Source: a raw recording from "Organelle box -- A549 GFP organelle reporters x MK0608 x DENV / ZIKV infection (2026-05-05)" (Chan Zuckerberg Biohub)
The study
Live A549 human lung adenocarcinoma cells carry one GFP organelle marker (SEC61B, TOMM20 or G3BP1) and one mCherry virus reporter. Wells combine MK-0608, which blocks viral genome replication, or its solvent DMSO with no infection or infection by dengue or Zika virus. They are imaged in 3D every 6 h on a spinning-disk confocal.

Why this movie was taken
It is one of 16 fields of well G2, uninfected and given DMSO: the vehicle control for uninfected MK-0608 cells (G3) and Zika-infected DMSO cells (G4). Top left: GFP-G3BP1, a stress granule marker (archive's maximum projection, possibly not the cells' whole depth). Top right: label-free phase, one plane. Bottom left: mCherry pAL17, a Zika translocation sensor; from general knowledge, such sensors are anchored in the endoplasmic reticulum and enter the nucleus once cut by viral protease. Bottom right: merge, GFP green, mCherry magenta. Four frames, at 0, 6, 12 and 18 h after the first; 0.353 µm per pixel. Contrast is fixed, with gamma 0.7; the brightest parts can saturate. Bleaching, drift and focus are uncorrected. Cells may move, divide or detach unseen between frames.

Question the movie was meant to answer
Without virus or drug, how are G3BP1 and the sensor distributed in these cells, and does that or the cell layer change over 18 h?

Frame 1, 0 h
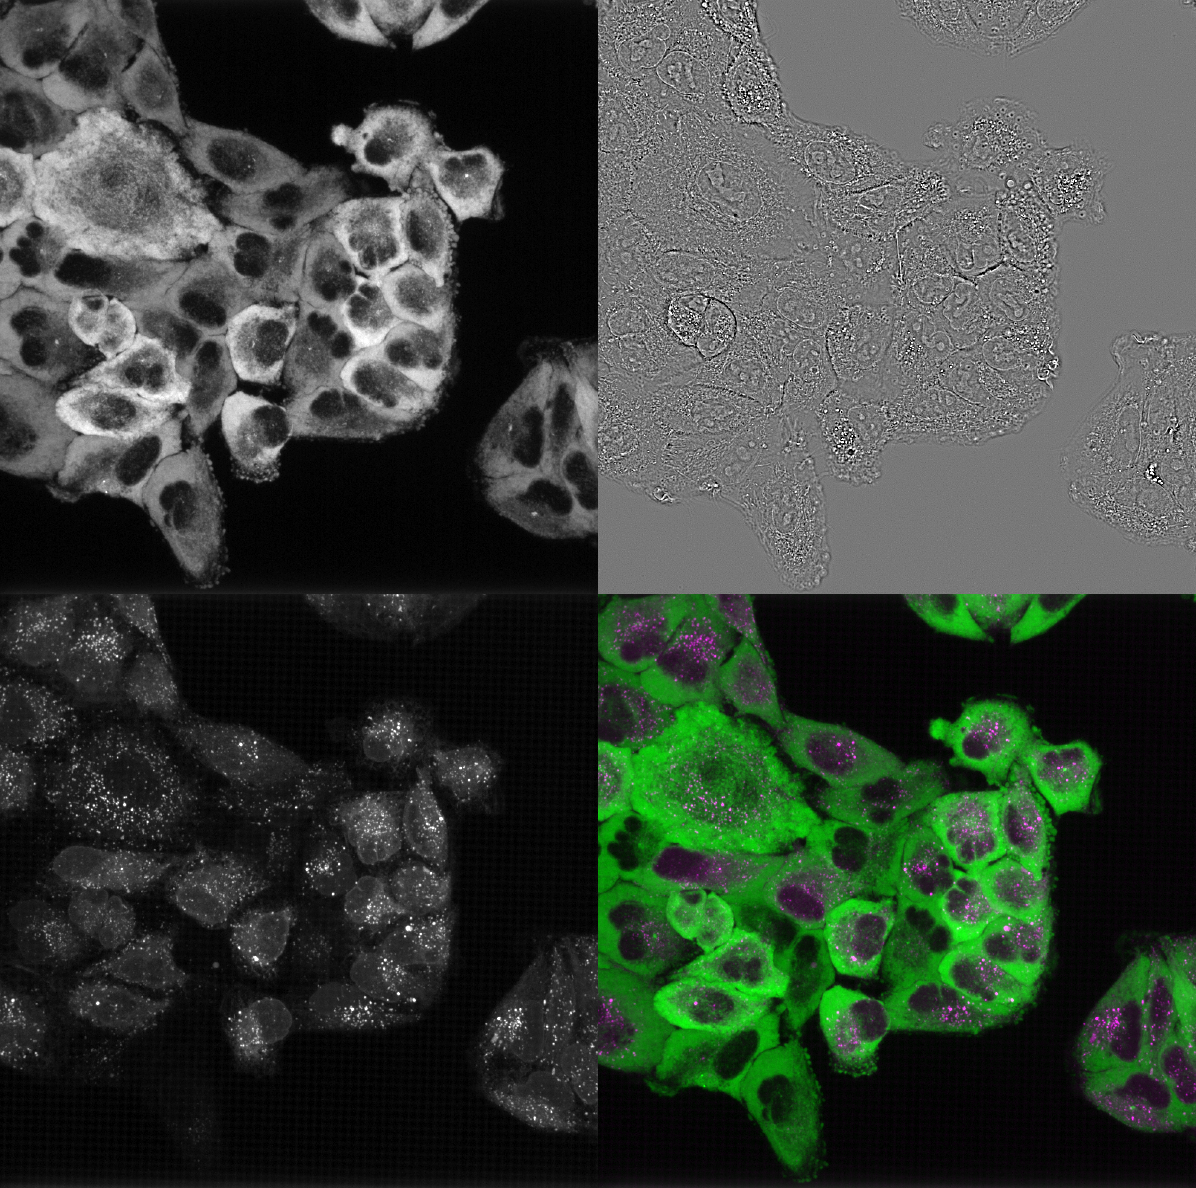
These A549 cells are epithelial-like lung carcinoma cells growing as cohesive islands with free edges, and here they show the unstressed, uninfected state. G3BP1 is an RNA-binding protein that normally stays dispersed in the cytosol; when stress stalls translation, it condenses with untranslated mRNA into stress granules. Its GFP signal fills the cytoplasm and leaves most nuclei dark, with only an occasional small bright dot, so there is no widespread granule assembly. Its level differs severalfold between neighbours, probably reflecting uneven expression and cell thickness.

The pAL17 sensor should remain on the ER until viral protease frees it to enter the nucleus. Some cells do show fine nuclear rims and reticular strands, as ER anchoring predicts, but puncta dominate, often clustered beside the nucleus. The puncta do not match G3BP1 accumulations; they may be sensor aggregates or lysosomes, where mCherry can stay fluorescent and separate from its fusion partner [PMC3931630]. Most nuclei in sensor-expressing cells also carry diffuse signal, typically about as bright as the haze around them. With no virus present, this is presumably freed mCherry, background cleavage or light from ER above and below the nucleus, and it sets the baseline for judging Zika-infected wells.

Many nuclei are lobed or multiple, and one very large, flat cell may be polyploid. A tightly apposed rounded pair could be recent daughters. The next frames test whether this baseline holds without virus or drug.

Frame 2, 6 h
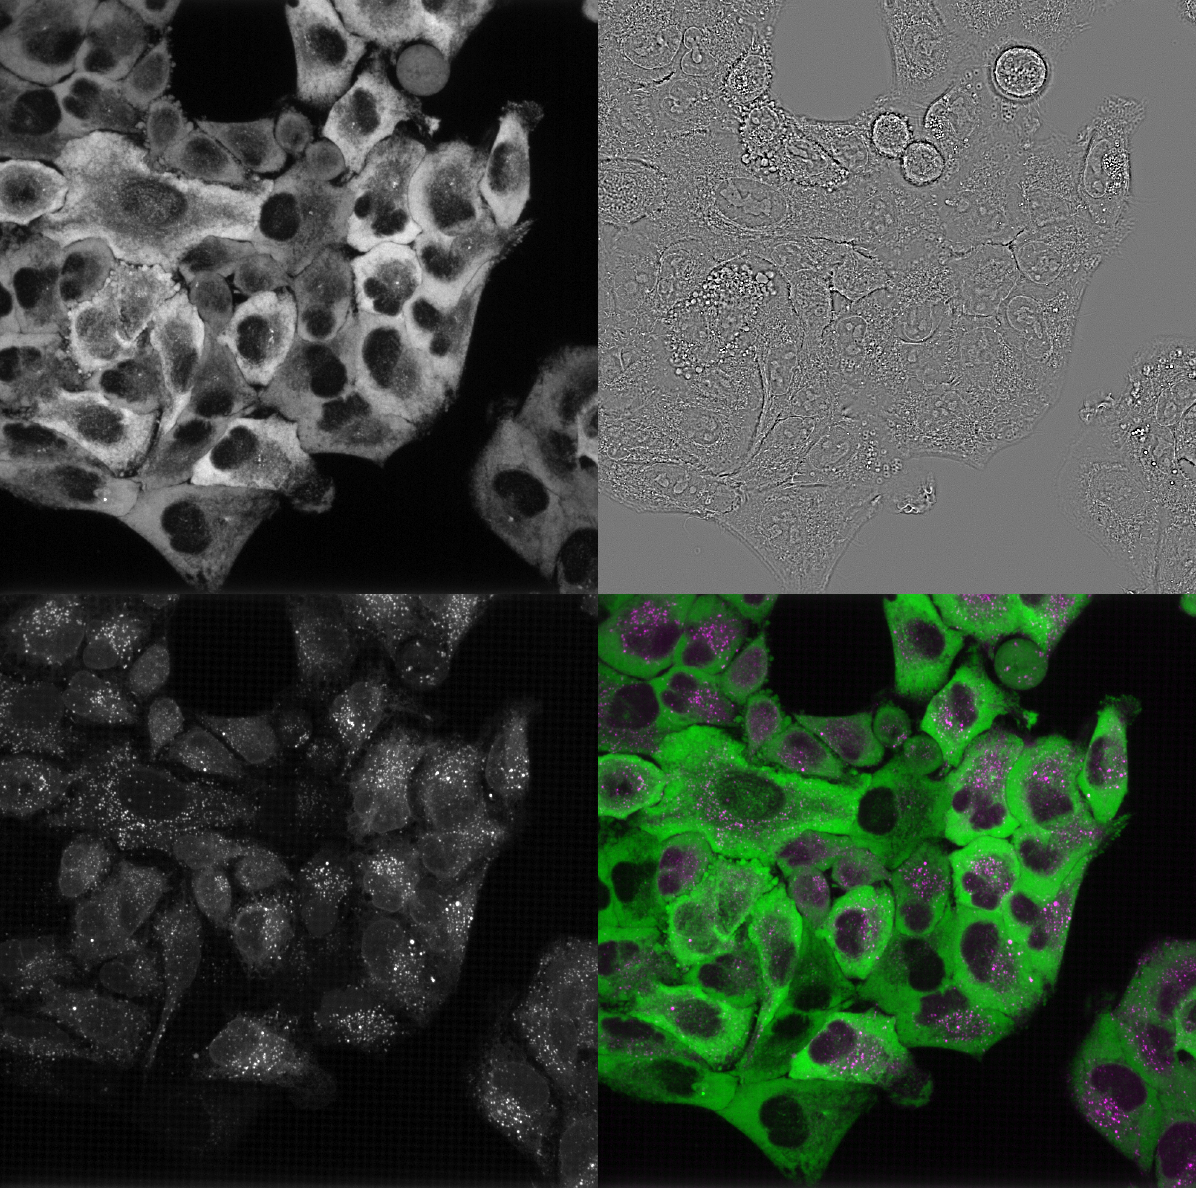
The uninfected cells are still spreading and appear to be dividing, with no sign of a stress response. The main island's outer margin has advanced, helping raise the cell-covered area from about 58% to 68% of the field, and its ragged, knobbly fringe has become smoother, with taut concave arcs in places. Cells now nearly bridge the gap to the upper island, and the very large flat cell has stretched a long arm between its neighbours. Actin-driven lamellae pulling against adhesions probably drive this.

Near the gap, one sphere about 19 µm across has G3BP1 throughout and no dark nucleus, as expected when the nuclear envelope breaks down in mitosis. Two touching spheres nearby, each about 13 µm across, are probably new daughters; dying, detaching cells could also round up, but their smooth outlines make that less likely. The earlier rounded pair has flattened into two larger neighbours whose nuclei show as darker areas in the sensor signal, which strengthens the reading of that pair as daughters respreading after division. Refractile vesicles or blebs still crowd its margin, and similar ones edge a few cells beside the gap; incomplete spreading is the likelier cause, though local damage is possible.

G3BP1 remains dispersed, and the sensor remains mostly punctate without marked nuclear accumulation.

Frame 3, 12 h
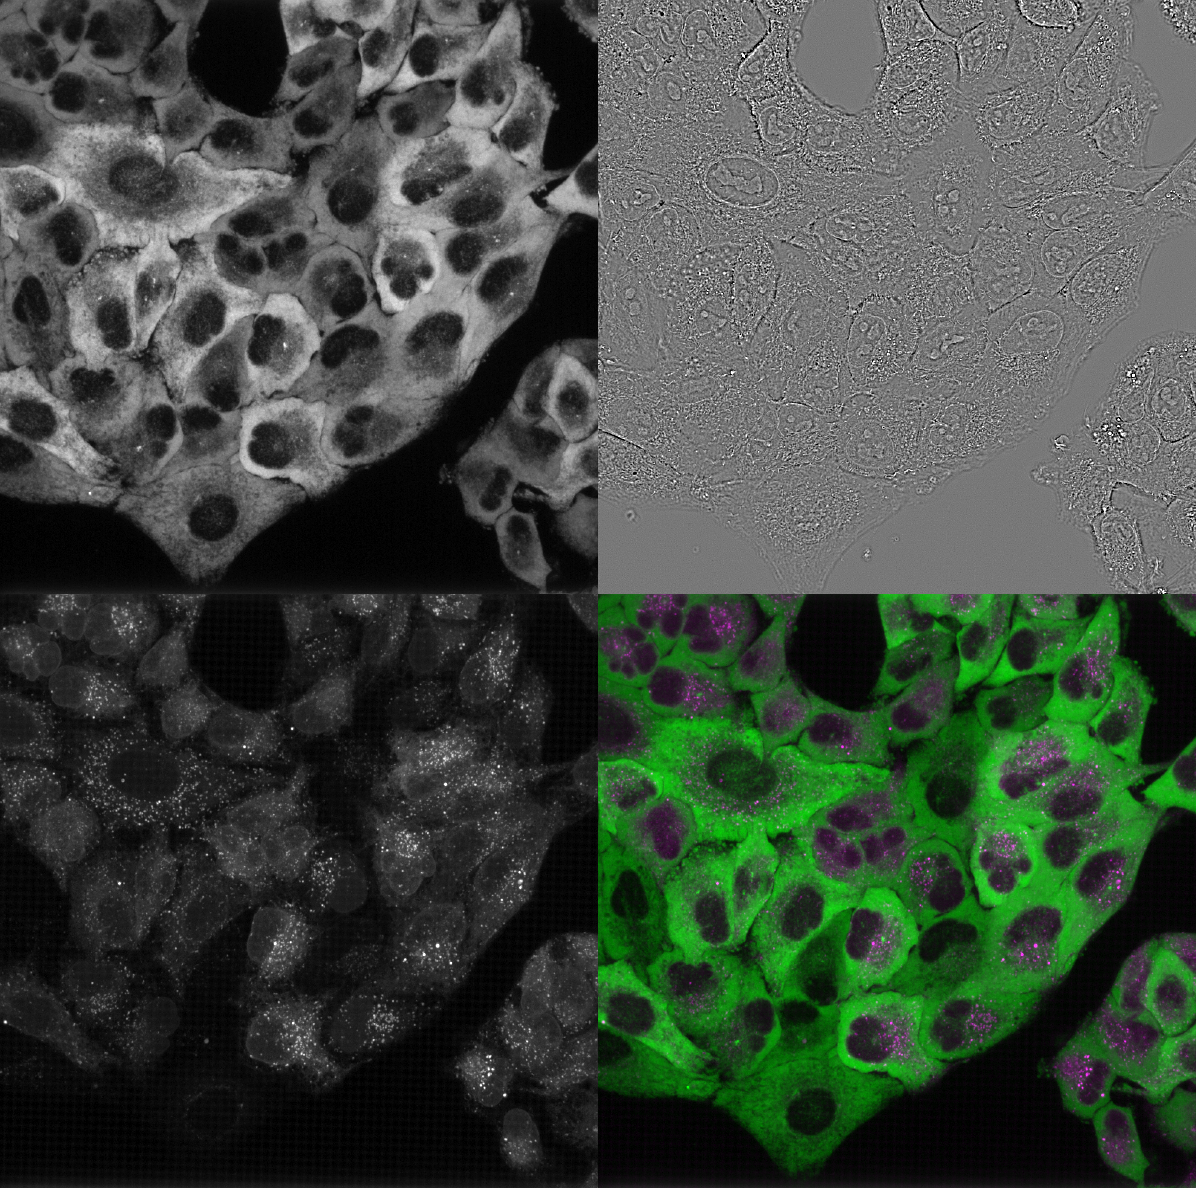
The uninfected cells have gone on spreading and reconnecting into a more continuous sheet, as expected of a healthy, unstressed layer, and now cover about 76% of the field. The main and upper islands have joined, partly enclosing the cell-free gap, and the outer margin has advanced into a smoother, convex front. One cell reaches the main island by a thin process. The neighbouring island instead looks more ragged and less spread along its near edge, so the remodelling is not uniform.

All three spheres are gone, and flattened cells with dark nuclei occupy their sites, which fits mitotic exit and daughters respreading, although six-hour gaps hide the divisions themselves. The bleb-edged pair in the main island has spread further into flat cells with clear nuclei, so both survived. The lowest cell's nucleus, lobed at 0 h with a small separate-looking piece and still notched at 6 h, is now smooth and rounded. Nuclear lobing in these cells can therefore be lost within hours, without a division seen.

G3BP1 stays dispersed. The sensor remains mainly punctate without strong nuclear accumulation, but its puncta are dimmer than at 0 h. Its faint rim around the lowest cell's nucleus fits ER and nuclear-envelope anchoring.

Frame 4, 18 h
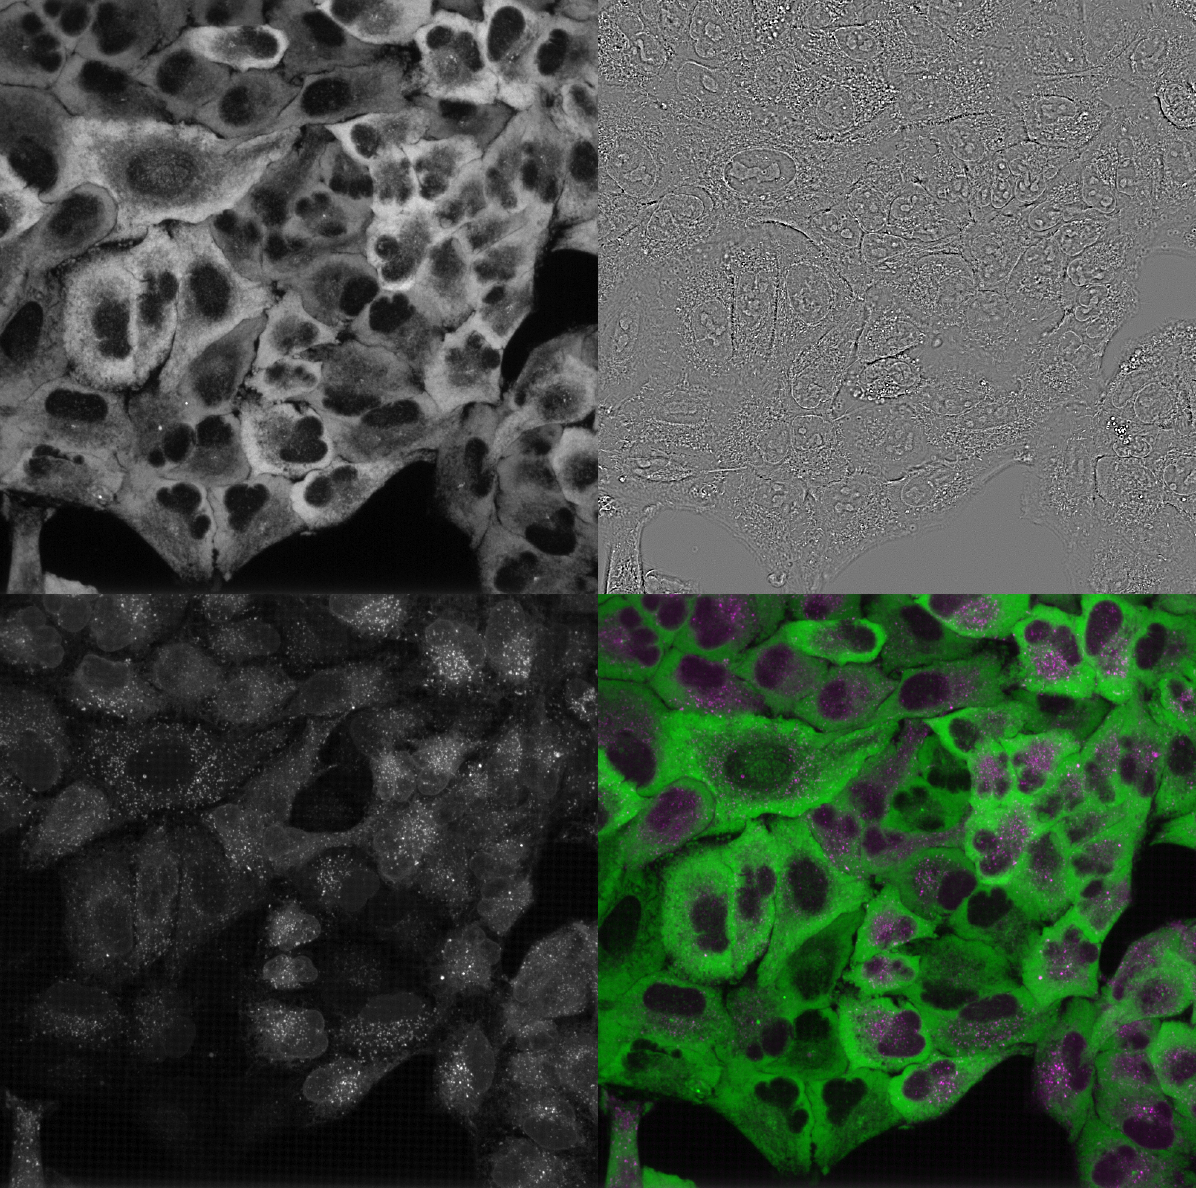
The uninfected cells have kept proliferating and knitting into a sheet that covers about 86% of the field: the upper gap is closed, and the neighbouring island now touches the main one, reversing its earlier ragged, less-spread edge. Division is clearer here than before. The lowest cell, with one rounded nucleus at 12 h, is replaced by two adjoining cells sharing a narrow, irregular border, almost certainly its daughters. A sensor-poor cell in the island's centre has likewise given way to a sensor-poor pair, as expected if daughters inherit similar reporter expression. A cell rich in both reporters has probably divided too, leaving two small cells rich in both.

Nuclei in these pairs are notched, lobed or in several pieces. In both sensor-poor lineages the mother's nucleus was lobed at 0 h and rounded before division, so lobing may arise as nuclei re-form after mitosis and then relax, although chromosome missegregation is also possible. Some other cells keep lobed nuclei across frames. The very large flat cell remains undivided.

G3BP1 stays diffuse, without widespread granules, and the sensor stays mostly punctate with nuclear haze at its earlier level. The puncta are no sparser per cell area and no more blurred than at 0 h, but their typical brightness is about a third lower while the surrounding haze is unchanged; bleaching, turnover or dilution by growth could each contribute. Over 18 h the layer thus grows and rearranges while both reporters keep their locations, including the nuclear background against which Zika-infected cells must be judged.

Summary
These uninfected, DMSO-treated A549 cells behaved as a growing epithelial-like sheet, covering about 58% of the field at 0 h and 86% at 18 h. At 0 h they formed separate islands with ragged fringes. By 6 h the main island's margin had smoothed and advanced, probably driven by actin-rich lamellae. One rounded cell with G3BP1 throughout was probably in mitosis, and two smaller spheres nearby were probably daughters. A pair rounded at 0 h had flattened into two neighbours that survived to 18 h. By 12 h the spheres had been replaced by flattened cells, and the main and upper islands had joined. By 18 h the gap between them had closed and the neighbouring island touched the main one. The lowest cell had given way to two adjoining cells, almost certainly its daughters, although six-hour gaps hid every division.

G3BP1, which condenses with untranslated mRNA during stress, stayed dispersed in the cytoplasm throughout. The pAL17 sensor, expected to stay on the ER unless viral protease cuts it, remained mostly in cytoplasmic puncta, often beside the nucleus, with diffuse signal in most nuclei of sensor-expressing cells.

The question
Without virus or drug, G3BP1 is diffuse in the cytoplasm, largely excluded from nuclei, with only occasional small dots. The sensor is mostly punctate, and its nuclear haze is typically about as bright as the haze around the nucleus (median ratio 0.9 to 1.0 in every frame). Neither reporter changes location. Their brightness does drift: the puncta dim by about a third while the haze holds, and mean G3BP1 signal per cell area falls by nearly a fifth. The sensor puncta also dim in another field of this well and in an uninfected MK-0608 field, so this dimming needs neither virus nor drug. The layer spreads, divides and merges throughout.

The movie answers the question clearly for distribution and layer growth, but only partly beyond that. Nuclei were outlined only approximately, few cells could be followed, brief stress granules could fall between frames, and bleaching cannot be separated from real loss of signal. For scale, in one Zika-infected field of the experiment the same nuclear ratio rose from about 0.8 to 1.8 by 12 h, and many cells held bright G3BP1 granules at 18 h; this control shows neither. Single fields cannot give the size of such differences between wells.

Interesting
1. Nuclear lobing comes and goes. The lowest cell's nucleus is lobed at 0 h, rounded at 12 h, and its presumed daughters' nuclei are lobed again at 18 h; a sensor-poor central lineage does the same. Nuclei may re-form unevenly after mitosis and then relax, as defective nuclear reassembly is known to cause lobulation in other cells [PMC4350100], or chromosomes may missegregate. I am fairly confident of the shape changes, not their cause, and some cells stay lobed throughout. Imaging labelled histone and lamin every few minutes would separate these.

2. Sensor puncta dominate without virus, although fine nuclear rims and reticular strands in some cells fit ER anchoring. The puncta may be sensor aggregates or lysosomes, where mCherry persists and can be released from its fusion partner [PMC3931630]. The pattern is certain, its identity unknown. Lysosome and ER co-labelling, plus blots for sensor fragments and a cleavage site the viral protease cannot cut, would test this and the source of the nuclear haze.

3. The very large flat cell never visibly divides but changes shape, extending an arm by 6 h. It may be polyploid or senescent; I hold this loosely, because 18 h without division is not proof of arrest. DNA content, EdU incorporation and p21 staining, with longer tracking, would test it.

